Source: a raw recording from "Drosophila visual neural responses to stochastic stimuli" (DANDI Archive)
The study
The authors change ion channel expression in single cell types of the fly motion-detection circuit and ask how the timing of excitatory and inhibitory inputs sets speed tuning. T4 cells (light edges) receive excitation from Mi1 and Tm3 and inhibition from Mi4 and CT1.

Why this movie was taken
It is one of many recordings of visual responses in control and manipulated flies, not chosen for what it shows. A living female Drosophila melanogaster is imaged by two-photon microscopy (930 nm) in the optic lobe. Tm3 neurons carry GCaMP6f (brighter when calcium rises); the RNAi against the calcium channel cacophony is in Mi1, not in the imaged Tm3 cells. One fluorescence panel, fixed contrast, 195 frames over 59.69 s, about 0.31 s apart. Each averages 4 raw frames (7965-8744 of 11577), so fast changes are blurred; times assume 13 Hz (the series header says 3 Hz, taken to be an error). Frames appear already motion-corrected, which can leave black margins and jumps; bleaching is uncorrected. Stripes or uniform flicker are probably stray stimulus light. The session used visual stimuli, but what was shown during this clip, and when, is not stored. Scale and orientation are unknown.

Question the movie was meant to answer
How does calcium in Tm3 neurons vary over time and place during a visual stimulus session when cacophony is targeted in Mi1?

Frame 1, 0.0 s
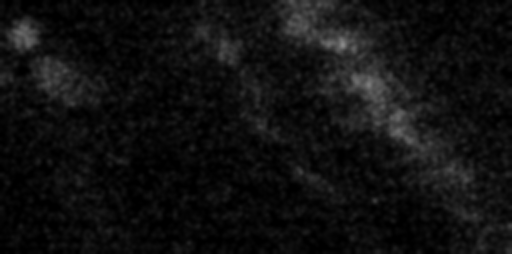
Tm3 neurons are columnar cells of the fly's medulla, repeated across the visual map. Other work shows that lamina L1 cells release less glutamate onto them when light increases, which relieves inhibition, so Tm3 depolarises to brightening. Calcium then enters its terminals and drives acetylcholine release onto T4 dendrites in medulla layer M10, alongside excitation from Mi1. Mi4 and CT1 supply inhibition, and the relative timing of these inputs helps set T4's direction and speed tuning.

Cacophony is the main presynaptic calcium channel for transmitter release. Its knockdown here is in Mi1, so Tm3 keeps its own channels, and any change in Tm3 calcium would have to arise through circuit connections. Without a control recording, this clip alone cannot show such an effect.

At this moment Tm3 calcium is low to moderate and uneven. GCaMP6f is strongest in a slanting band of neuropil, where brighter clumps probably mark arbors or terminals of neighbouring columns. A fainter, roughly parallel band may be another Tm3 layer, and the two rounded patches farther away could be terminals elsewhere or cell bodies. Brightness also depends on indicator expression and focus, so one frame cannot separate resting fluorescence from a visual response.

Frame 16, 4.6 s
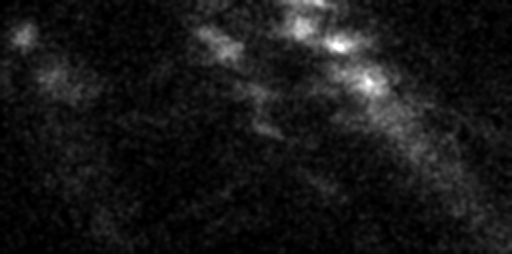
Tm3 neurons in one part of the medulla map have just taken up calcium, and not all their parts started together. GCaMP6f only fluctuates until 3.4 s. At 3.7 to 4.0 s the near end of the fainter band strengthens by about half, a thin neurite appears between that band and the rounded patches, and the far end of the main band rises slightly. Three or so clumps at the near end of the main band follow, nearly doubling within one 0.31 s frame at 4.6 s. The adjoining columns gain only about a third and the rounded patches hardly change, which argues against stray stimulus light or a field-wide brightness change.

The matching ends of the two bands rising within a second supports the idea that both are layers of the same Tm3 columns. An earlier start in one layer is possible, because Tm3 receives L1 input on dendrites in layers M1 and M5 and has its output in M9/10 (PMC6845231), but which bands these are is not established.

The likely cause is brightening on the eye: L1 releases less glutamate, Tm3 depolarises, and calcium enters through voltage-gated channels. The stimulus timing is unknown, so spontaneous activity cannot be excluded.

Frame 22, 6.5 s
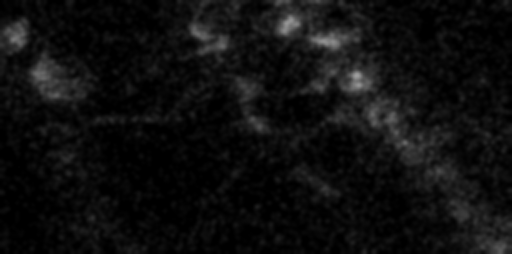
Tm3 calcium stays high for just over a second in the active columns, peaks late, then clears. GCaMP6f in the clumps dips slightly at 5.2 s and is strongest at 5.5 s, about two and a half times its level before the response. The adjoining columns rise by about half in that same frame, so the drive may have reached them too, although blurred light from the clumps could contribute. The clumps are close to their resting level by 6.2 s, and the adjoining columns and the matching end of the fainter band dim with them. The rounded patches do not fade, so bleaching or a field-wide change cannot explain the fall.

Probably the drive ended or adapted: L1 inhibition returned or Tm3 depolarisation decayed, voltage-gated channels closed, and pumps and exchangers removed calcium. A response of about a second fits sustained or repeated input, but the stimulus is unknown. Acetylcholine release onto T4 would probably fall too.

The thin neurite beyond the fainter band is still visible at 6.5 s, so not every Tm3 process has returned to rest. The tissue also moves and blurs between frames, which makes small single-frame changes uncertain.

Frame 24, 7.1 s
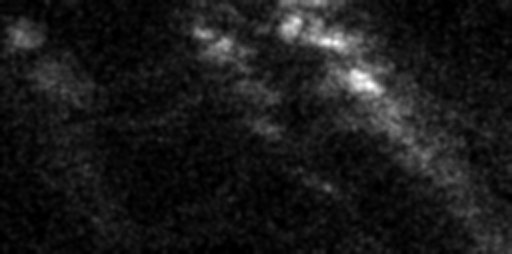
Tm3 columns at the same end of the map appear to load with calcium again, less than a second after the last response had faded. GCaMP6f is dim and blurred there at 6.8 s, then rises sharply in the same clumps by 7.1 s, with a weaker rise in the adjoining stretch of the main band. The matching end of the fainter band brightens too, as expected if both layers belong to the same depolarising cells.

The larger rounded patch dims as the columns brighten, so a field-wide gain in light cannot explain the rise. Tissue movement might contribute, because that patch loses definition and the thin neurite nearly disappears.

A second rise suggests that Tm3 channels and calcium clearance recover quickly enough to follow renewed drive, probably another local brightening relayed through L1. Two events about 2.5 s apart do not establish a rhythm, and spontaneous activity remains possible.

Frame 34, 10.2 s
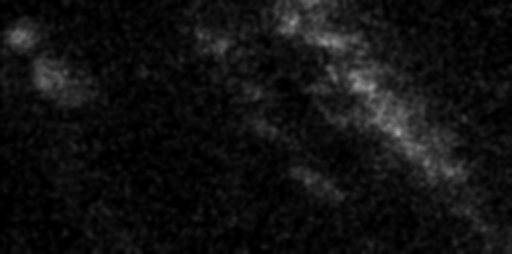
The active Tm3 columns hold raised calcium for about two more seconds, then clear it. GCaMP6f in the clumps peaks at 7.4 s, dips at 7.7 s, recovers by 8.0 s, is strongest at 8.6 s and falls in steps to rest by 10.2 s. The indicator itself decays within a few hundred milliseconds, so calcium entry was probably sustained or renewed, perhaps by repeated brightening relayed through L1. The single-frame dips are uncertain because focus softens.

The adjoining columns join the last peak. Their signal rises by about two thirds and peaks at 9.2 s, some 0.6 s after the clumps, then returns close to rest. Blurred light from the clumps would rise and fall with them, so this later peak is probably the columns' own calcium. An edge or bright patch crossing neighbouring points of the visual map could produce the delay. The band is nearly even by 10.2 s because both stretches have cleared.

The thin neurite is almost gone by 9.2 s and the matching end of the fainter band has fallen faster than the clumps, while the rounded patches stay well defined. That favours true clearance over defocus. Fine processes reaching from the main band toward the fainter one probably are Tm3 neurites, which fits both layers belonging to the same cells.

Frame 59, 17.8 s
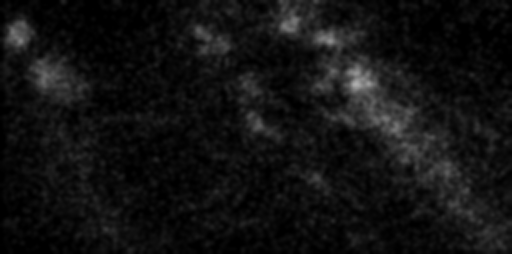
The Tm3 columns rest for about four seconds and then enter a second bout of calcium loading, about 10 s after the first began. GCaMP6f in the clumps is low at 11.4 s, modestly higher at 12.6 s and low again at 14.2 s. The clumps rise from 14.5 s, are strong from 15.7 to 16.6 s with no single clear peak, and return to rest by 17.8 s. The 12.6 s rise is small enough to be refocusing.

The order resembles the first bout. At 13.8 to 14.2 s, before the clumps rise, the thin neurite beyond the fainter band returns, the near end of that band strengthens and the far end of the main band brightens. All three had gone dim between the bouts, so their return is more likely calcium than a chance change of plane. The adjoining columns rise only modestly, near 17.5 s, and the rounded patches show no comparable rise.

The repeated location and order suggest that these columns share a driven part of the visual map, probably through L1 disinhibition. Two bouts starting 10 s apart could be two presentations of a stimulus, though two alone cannot establish a rhythm, and locally higher spontaneous activity would still fit.

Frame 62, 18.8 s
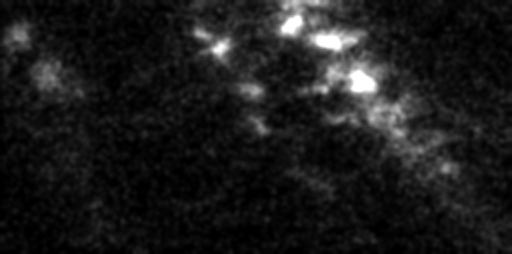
The same Tm3 columns load with calcium abruptly in a closing burst to this bout. GCaMP6f climbs a little from 17.8 to 18.5 s, then three clumps at the near end of the main band roughly double together within one 0.31 s frame and reach the top of the display range, so their true peak is hidden. Near-simultaneous entry suggests a shared drive, probably brightening relayed through L1 that opens voltage-gated channels across several columns.

The matching end of the fainter band rises in the same frame, short processes beside the main band brighten, and the adjoining columns gain about two thirds, so more of the map takes part than the three clumps. The far end of the main band does not join. Focus sharpens too, and the larger rounded patch brightens by about half with it, so part of the jump is optical. The smaller patch barely changes, and the clumps stay this bright as focus softens, so a strong calcium rise remains the better explanation.

This burst follows the 8.6 s burst by 10.2 s and comes at the same stage of its bout. That makes an externally timed drive, such as a repeated stimulus or its ending, more likely than independent spontaneous events.

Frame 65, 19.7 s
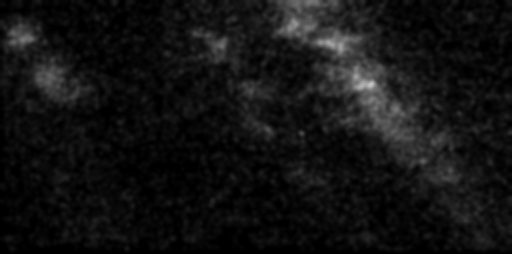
The active Tm3 columns clear most of their calcium within about a second, ending the bout. GCaMP6f in the three clumps is still near its peak at 19.1 s, has lost about a third of its rise by 19.4 s and drops steeply by 19.7 s. The adjoining columns decline in step, losing most of the extra signal they gained in the burst. Calcium entry probably stopped soon after the abrupt rise, as L1 inhibition returned or depolarisation adapted, and pumps and exchangers then removed calcium.

The side processes and the matching end of the fainter band already dim by 19.1 s, and the thin neurite beyond that band falls to near its resting level in the same frame. The first bout also ended with the neurite and fainter band ahead of the clumps. Thin neurites can clear calcium faster than bulky terminals, but the clumps began at the display limit, hiding any early fall, and focus softens at 19.1 s.

The rounded patches stay visible at 19.7 s and the fall spans several frames, so calcium decline remains the best explanation for the drop, even if blur exaggerates its last step.

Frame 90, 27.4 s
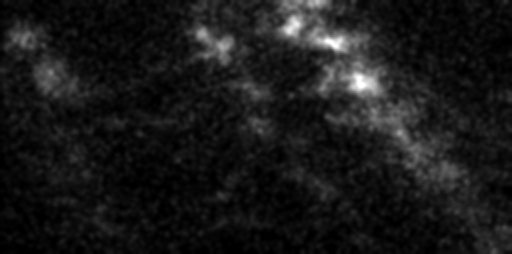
The Tm3 columns rest for about four seconds, then begin a third bout of calcium loading, again about 10 s after the last. GCaMP6f in the clumps is near rest by 20.0 s and lowest from 21.8 to 22.8 s, with brief weak rises at 20.6 and 23.4 s. At 24.0 to 24.3 s the thin neurite beyond the fainter band returns and the far end of the main band brightens by more than half. The clumps follow, more than doubling within one frame at 24.9 s, then fluctuate, with strong peaks at 25.8 and 27.4 s and dips at 25.5 and 26.2 s that partly coincide with blur. The rounded patches show little change.

Bouts starting near 3.7, 13.8 and 24.0 s point to a stimulus repeated about every 10 s, with several seconds of rest between. A control fly of the same study shows bouts at the same interval, so the rhythm is not made by the Mi1 knockdown.

The neurite runs from the fainter band toward a very faint third band beside the rounded patches. Tm3 has arbors in medulla layers M1, M5 and M9/10 (PMC6845231), so it probably links two medulla layers of a Tm3 cell. Repeated strong loading argues against cumulative adaptation silencing these columns.

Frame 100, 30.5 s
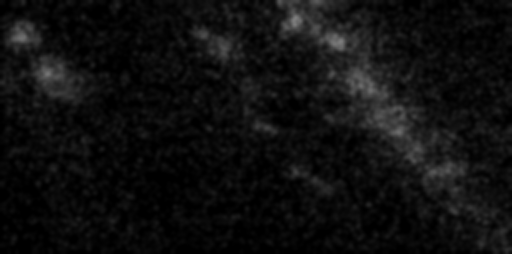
The active Tm3 columns keep calcium high for about 1.5 s more, reach a closing burst, then clear it within about a second. GCaMP6f in the three clumps dips briefly at 27.7 s, is steady from 28.0 to 28.6 s, peaks at 28.9 s, falls by 29.5 s and is at rest by 30.5 s. The adjoining columns rise by about a quarter and peak at 29.5 s, after the clumps. The rounded patches remain well defined, so calcium removal explains the fall better than defocus or bleaching.

The peak comes 10.1 s after the abrupt 18.8 s burst and 20.3 s after that at 8.6 s, so Tm3 repeats a burst just before each rest. The end of a stimulus, or a fixed feature near its end, could drive it. In other work, Tm3 responds transiently to a light step (PMC6845231). A bout of several seconds therefore probably reflects repeated brightening relayed through L1.

The fainter band holds steady up to 28.9 s and then falls faster than the clumps. The thin neurite is at rest by 29.2 s, while the clumps are still bright. The earlier bouts ended in the same order, which suggests faster clearance or earlier loss of drive in those parts of the cells, rather than a shifted focal plane.

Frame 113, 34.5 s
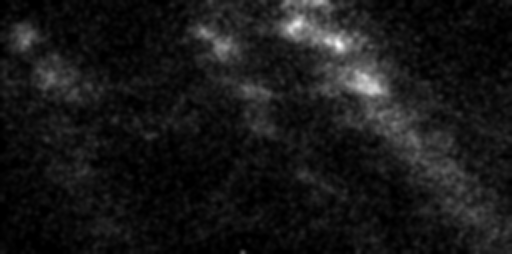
The Tm3 columns stay near rest for about three and a half seconds, then start a fourth bout. GCaMP6f in the three clumps is low from 30.5 to 33.8 s, apart from a small rise near 33.2 s. At 34.2 s the thin neurite beyond the fainter band reappears, the near end of that band strengthens by two thirds and the far end of the main band begins to brighten. The clumps follow at 34.5 s, nearly doubling in one frame and exceeding their 33.2 s level by about 60%. Blur at 33.8 s does not account for that.

The far end reaches about twice its resting signal by 34.5 s, so the drive is not confined to the clumps, while the adjoining columns between them and the far end change little. A patterned stimulus exciting separated parts of the map could do this, probably by L1 disinhibition opening voltage-gated channels; surround inhibition of the columns between is also possible. The rounded patches barely change.

The bouts have now begun near 3.7, 13.8, 24.0 and 34.2 s. This regular spacing supports a timed stimulus and makes independent spontaneous events unlikely. The columns remain excitable after their long third bout.

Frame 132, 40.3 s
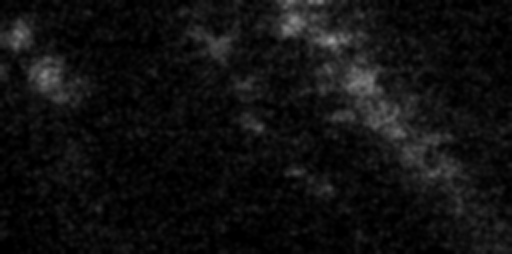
The Tm3 columns sustain this bout for about five seconds, with two interruptions and a closing burst, and return to rest by 40.3 s. GCaMP6f in the three clumps peaks at 34.8 s, falls back to rest at 36.0 s, is high again from 36.3 to 37.8 s, drops at 38.2 s, and reaches its highest level at 39.1 to 39.4 s. It is nearly back to rest by 40.0 s. The 36.0 and 38.2 s lows may be partly blur.

The final fall is mostly calcium clearance, because the rounded patches stay well defined while the clumps collapse. The burst comes 10.5 s after the last one, at the same stage of its bout, which supports a repeated external drive relayed through L1, and its strength shows that these columns are not fatiguing. The adjoining columns gain nearly half and peak at 39.7 s, one frame after the clumps.

The matching stretch of the fainter band stays raised through 37.8 s, apart from single weak frames, and joins the burst. The far end of the main band is brightest at 34.8 s and declines to rest by 39.4 s. Separate parts of the map are therefore most active at different stages of the bout, as a changing or moving stimulus would produce.

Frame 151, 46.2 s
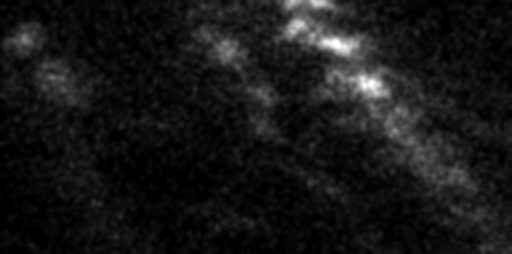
The Tm3 columns rest for about four seconds, then begin a fifth bout in two steps. GCaMP6f in the clumps stays low from 40.3 to 44.9 s, apart from weak single-frame rises. At 44.3 s the thin neurite beyond the fainter band returns, the near end of that band rises and the far end of the main band brightens by about half, 10.1 s after the same parts led the previous bout. The clumps follow at 45.2 s, all three rising together by at least half in one frame, and become very bright by 46.2 s. The rounded patches do not brighten, so this is again calcium entry, probably through L1 disinhibition.

The neurite and fainter band have now led the clumps at the start of every bout, by roughly 0.3 to 1.5 s. A chance shift of focus would not keep that order. The parts that lead may belong to columns that the stimulus reaches first, or to an arbor layer that receives its input before the main band responds.

The adjoining columns' modest rise at 41.2 s is too brief to interpret, and they scarcely join this first part of the bout.

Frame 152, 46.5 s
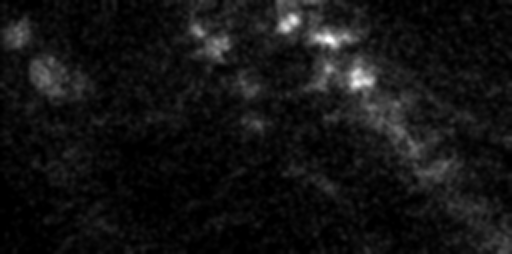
The active Tm3 columns hold their calcium high for at least another 0.3 s, with no clear further rise or clearance. GCaMP6f in the main-band clumps stays near the top of the display range, so a modest change at their brightest points would be hidden. The indicator decays over a few hundred milliseconds, so this could reflect continued entry or simply slow decay after the rise.

The clumps look more compact and a short side process beside them is more distinct. However, the rounded patches and both bands shift together in this frame, so the brain probably moved and brought a slightly different plane into focus. The new small spot beside the matching end of the fainter band, and the dimming farther along it, are therefore not safe evidence of calcium moving between arbors. Activity remains strongest in the same columns. The far columns are much weaker, but still about half above their resting level, so the drive probably covers more of the visual map than the clumps alone.

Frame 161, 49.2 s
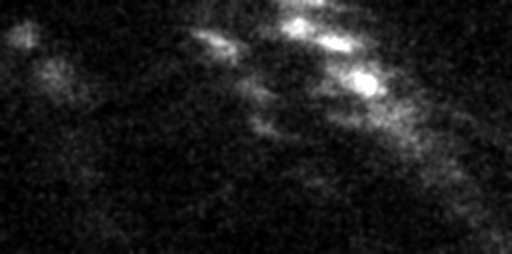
The active Tm3 columns keep calcium high until about 48 s, drop to rest for about half a second, then load again strongly by 49.2 s. GCaMP6f in the clumps dims at 46.8 s, recovers by 47.1 s and is high to 48.0 s; the single-frame 46.8 s dip is weak evidence because focus softens. The lows at 48.6 and 48.9 s reach resting level in two successive frames and the fainter band falls with them, so some clearance is likely.

Before that pause the response is unusually wide. The far end of the main band reaches more than twice its resting signal at 47.4 s, and the thin neurite beyond the fainter band is at its brightest at 48.0 s. Both then decline, and they are close to rest at 49.2 s, when the clumps nearly triple in one frame.

That rise is the closing burst, about 10 s after the one at 39.1 to 39.4 s. The near end of the fainter band more than doubles and so do the adjoining columns, too large a gain for blurred light alone, so the drive has probably reached them. The far end does not join. Renewed calcium entry through L1 disinhibition, timed by a repeating stimulus or its ending, explains this better than focus.

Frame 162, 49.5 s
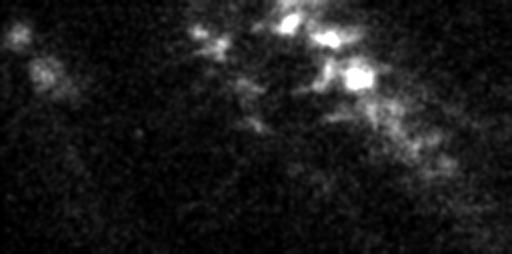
The active Tm3 columns keep their calcium high for at least another 0.3 s. GCaMP6f now reaches the display limit across most of the largest clump and in the cores of the other two, so calcium entry may still match or outpace clearance. However, the brain has moved and focus has sharpened: both bands and the rounded patches shift together, and the larger patch becomes better defined. Sharper focus concentrates the same light into smaller cores, so a further calcium rise is uncertain.

A hooked side process beside the largest clump is now distinct, probably a Tm3 neurite or arbor branch leaving the main band. It lies where a diffuse haze already glowed at 49.2 s, so it was more likely brought into focus than newly filled with calcium.

The adjoining columns hold more than twice their 48.9 s level after focus sharpens. Out-of-plane blur from the clumps would have shrunk with the sharper focus, so these columns have very probably taken up calcium themselves. The fainter band beside the clumps stays high but does not strengthen, and the far end of the main band stays near rest. The burst therefore spreads to neighbouring columns without covering the whole map.

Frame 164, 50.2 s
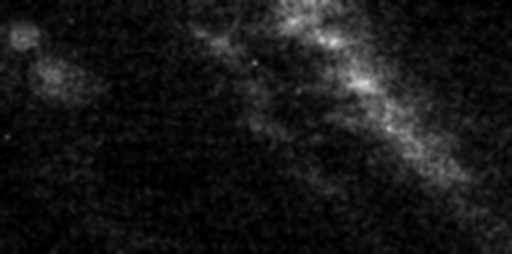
The active Tm3 columns clear most of their calcium within about 0.6 s, ending this burst. In the three clumps GCaMP6f shrinks to smaller cores by 49.8 s, some still at the display limit, then drops steeply by 50.2 s, losing about two thirds of its rise. Calcium entry probably stopped as L1 inhibition returned or depolarisation adapted, leaving pumps and exchangers to remove calcium. The last step is about as fast as the indicator itself can decay, so a shifted focal plane, suggested by the grainier, more diffuse main band, may exaggerate it.

The hooked side process fades by 49.8 s, before the clump beside it, which fits faster clearance from a thin neurite, although saturation hides any early fall in the clump. The matching end of the fainter band also loses its signal faster than the clumps, as at the end of most earlier bouts.

The adjoining columns are clearing as well, but more slowly: at 50.2 s they still keep more than half of the signal they gained. That delay fits columns that were recruited slightly later, as a stimulus crossing the map would do, and it leaves the band looking nearly even while both stretches are still falling.

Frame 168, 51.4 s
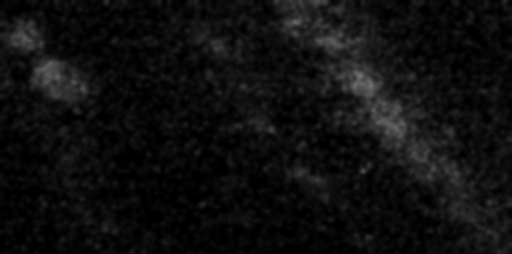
The Tm3 columns finish clearing calcium and settle to rest, with no new response for just over a second. GCaMP6f in the clumps reaches resting level at 50.5 s, changes little through 51.1 s and is lowest at 51.4 s. Pumps and exchangers probably removed the remaining calcium once entry had stopped. The matching end of the fainter band and the adjoining columns are also back near rest by 50.5 s, and the thin neurite is not visible. The rest begins about 10 s after the previous one, at the same point after a closing burst, which fits the gap between repeated stimuli.

The resting level of the clumps is about the same as in the earlier rests, so neither bleaching nor a slow build-up of calcium is evident over the movie so far. The extra dimming at 51.4 s affects clumps, adjoining columns and fainter band together, which suggests a slightly shifted plane rather than inhibition.

A separate stretch of the fainter band, beside the far columns, strengthens at 50.8 to 51.1 s and then weakens. The nearby main band does not rise with it, so refocusing is more likely than a local Tm3 response.

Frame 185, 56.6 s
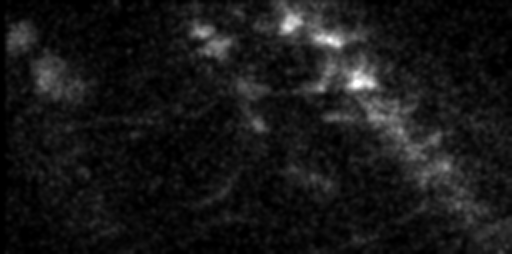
The Tm3 columns stay mostly at rest for about four seconds, then begin a sixth bout. GCaMP6f in the clumps is low to moderate from 51.4 to 55.4 s, with brief rises at 52.3 and 54.2 s. The first is strongest in the clump nearest the adjoining columns and in those columns, so a weak local response and refocusing cannot be told apart. At 54.5 to 54.8 s the thin neurite beyond the fainter band returns and the far end of the main band about doubles its resting signal. The clumps strengthen from 55.7 s and are bright by 56.6 s, while the rounded patches barely change.

The start falls about 10 s after the fifth bout, with the neurite and far end leading the clumps as before. Renewed calcium entry through L1 disinhibition, driven by a repeating stimulus, remains the best explanation. The neurites brighten when a bout starts and fade when it ends, so they probably report Tm3 calcium, although focus also affects how sharply they appear.

The hooked side process returns in the same place, so it is a stable part of the arbor rather than new growth. From it a thin neurite runs to the fainter band, whose matching end brightens too. This is clear structural support for the two bands being layers of the same Tm3 cells.

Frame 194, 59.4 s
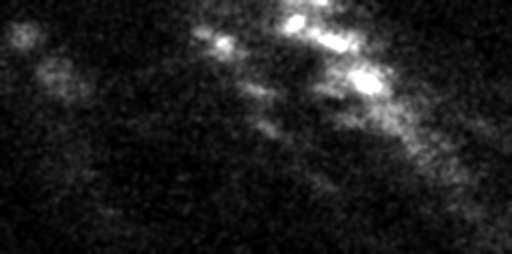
The active Tm3 columns reach a first peak, fall back partly, then end the clip in another closing burst. GCaMP6f in the three clumps is strongest at 57.2 s, and the adjoining columns follow one frame later. The clumps are weaker at 57.8 s, where blur probably deepens the low, and fluctuate through 58.8 s. They then rise in two frames, by about half at 59.1 s and again by nearly half at 59.4 s, reaching the display limit and hiding the true peak. The far end of the main band falls as they rise and the larger rounded patch hardly changes, so strong calcium entry, probably through L1 disinhibition, fits best.

The matching end of the fainter band rises with the clumps, as do patches farther along it, and the adjoining columns gain about three quarters in the last frame. The burst therefore reaches neighbouring columns, as in the previous bout.

This burst follows the 49.2 to 49.5 s one by about 10 s. Six bouts with the same spacing and the same late burst make a timed stimulus, or its ending, the likely cause. Tm3 remains responsive after a minute. A control fly shows the same rhythm, but an effect of Mi1 knockdown on response size cannot be inferred from this clip.

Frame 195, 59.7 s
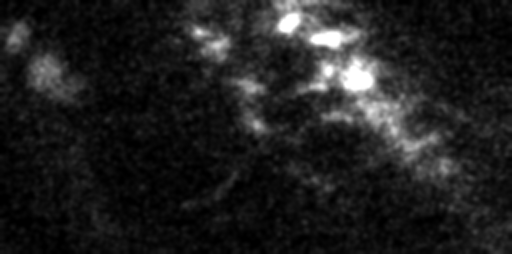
The active Tm3 columns still hold high calcium as the clip ends, so how this response clears is not recorded. GCaMP6f stays at the display limit in the cores of all three clumps, which hides any further rise or early fall. After only 0.3 s, either continued calcium entry or the indicator's slow decay could keep them bright.

The hooked side process and a bright spot on it stand out beside the largest clump, and a thin neurite appears beyond the fainter band. Both bands and the rounded patches shift together and sharpen, and the larger patch brightens by over 40%, so the brain probably moved and refocused these processes rather than newly filling them with calcium.

The adjoining columns gain a little more while the clumps do not, reaching about twice their resting level. Refocusing could supply the last increment, but they had already risen strongly in the softer previous frame, and they also peaked slightly after the clumps in several earlier bursts. Wider recruitment is therefore likely. The matching end of the fainter band splits into smaller spots and weakens slightly, while the parts of that band nearer the adjoining columns strengthen, which fits activity that has moved a little along the map or a changed plane.

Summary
Tm3 neurons relay brightening through the medulla to T4: in other work, light reduces L1 glutamate release onto Tm3, which depolarises and takes up calcium (PMC6845231), and Tm3 excites T4 with acetylcholine (PMC8891015). In this movie, Tm3 calcium rose in six bouts of about six seconds, starting near 3.7, 13.8, 24.0, 34.2, 44.3 and 54.5 s, separated by rests of about four seconds. The strongest signal was always in the same few columns, seen as about three GCaMP6f clumps at one end of the main band. A thin neurite, and usually the fainter band and the far end of the main band, rose first; the clumps followed up to 1.5 s later, fluctuated, and ended with a burst at 8.6, 18.8, 28.9, 39.4, 49.5 and 59.4 s. Adjoining columns joined these bursts, and in four of six peaked one or two frames after the clumps. The far end did not join them. In the five completed bouts the clumps cleared within one to two seconds, probably by pumping and exchange once entry stopped. Resting levels did not drift and late bursts were as strong as early ones, so neither bleaching nor fatigue was evident. The common period of about 10 s makes a repeated visual stimulus the likely driver.

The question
The movie answers the question largely for time and place. Calcium was at rest at 0.0, 17.8, 30.5 and 51.4 s, high at 34.5 s, and strongest at 49.5 and 59.7 s. The main clumps rose most, the adjoining columns mainly in the closing bursts, and the far end mostly early in each bout, at low signal. Of the rounded patches, probably cell bodies, the smaller rose by about a tenth in the bouts and the larger followed focus. Focus shifts, display saturation and frame averaging still limit single-frame changes and amplitudes. Stimulus times are not stored, so what was shown in each bout is unknown. A control fly shows bouts with the same 10 s period, in two layers and the neurites linking them. The rhythm therefore does not come from cacophony knockdown in Mi1, but one control with a different plane and contrast cannot show whether knockdown changes response size or timing.

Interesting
1. Parts of Tm3 clear calcium at different rates. In four of five completed closing bursts the fainter band lost its signal faster than the clumps, and the neurite was near rest while the clumps were still bright. This could mean local channels, buffering or inhibition, or an earlier end of drive. Confidence is moderate, because saturation affects the clumps. Test with fast volumetric imaging and a calcium-insensitive red marker in Tm3.

2. Different parts of the map are active at different stages of a bout: the far end early, the clumps throughout, the adjoining columns at the end and often slightly later. A stimulus moving across the eye would do this, as would surround inhibition lifted late. The pattern is clear; its cause is not. Map receptive fields with local flashes and compare with the recorded stimulus.

3. Each bout ends with a burst, although Tm3 responds transiently to a light step in other work (PMC6845231). The burst may be a response to the end of the stimulus, for example a return to a brighter screen. Confidence is high that it recurs, low on cause. Align imaging to stimulus onset and offset in control and knockdown flies, with Tm3 voltage recordings.

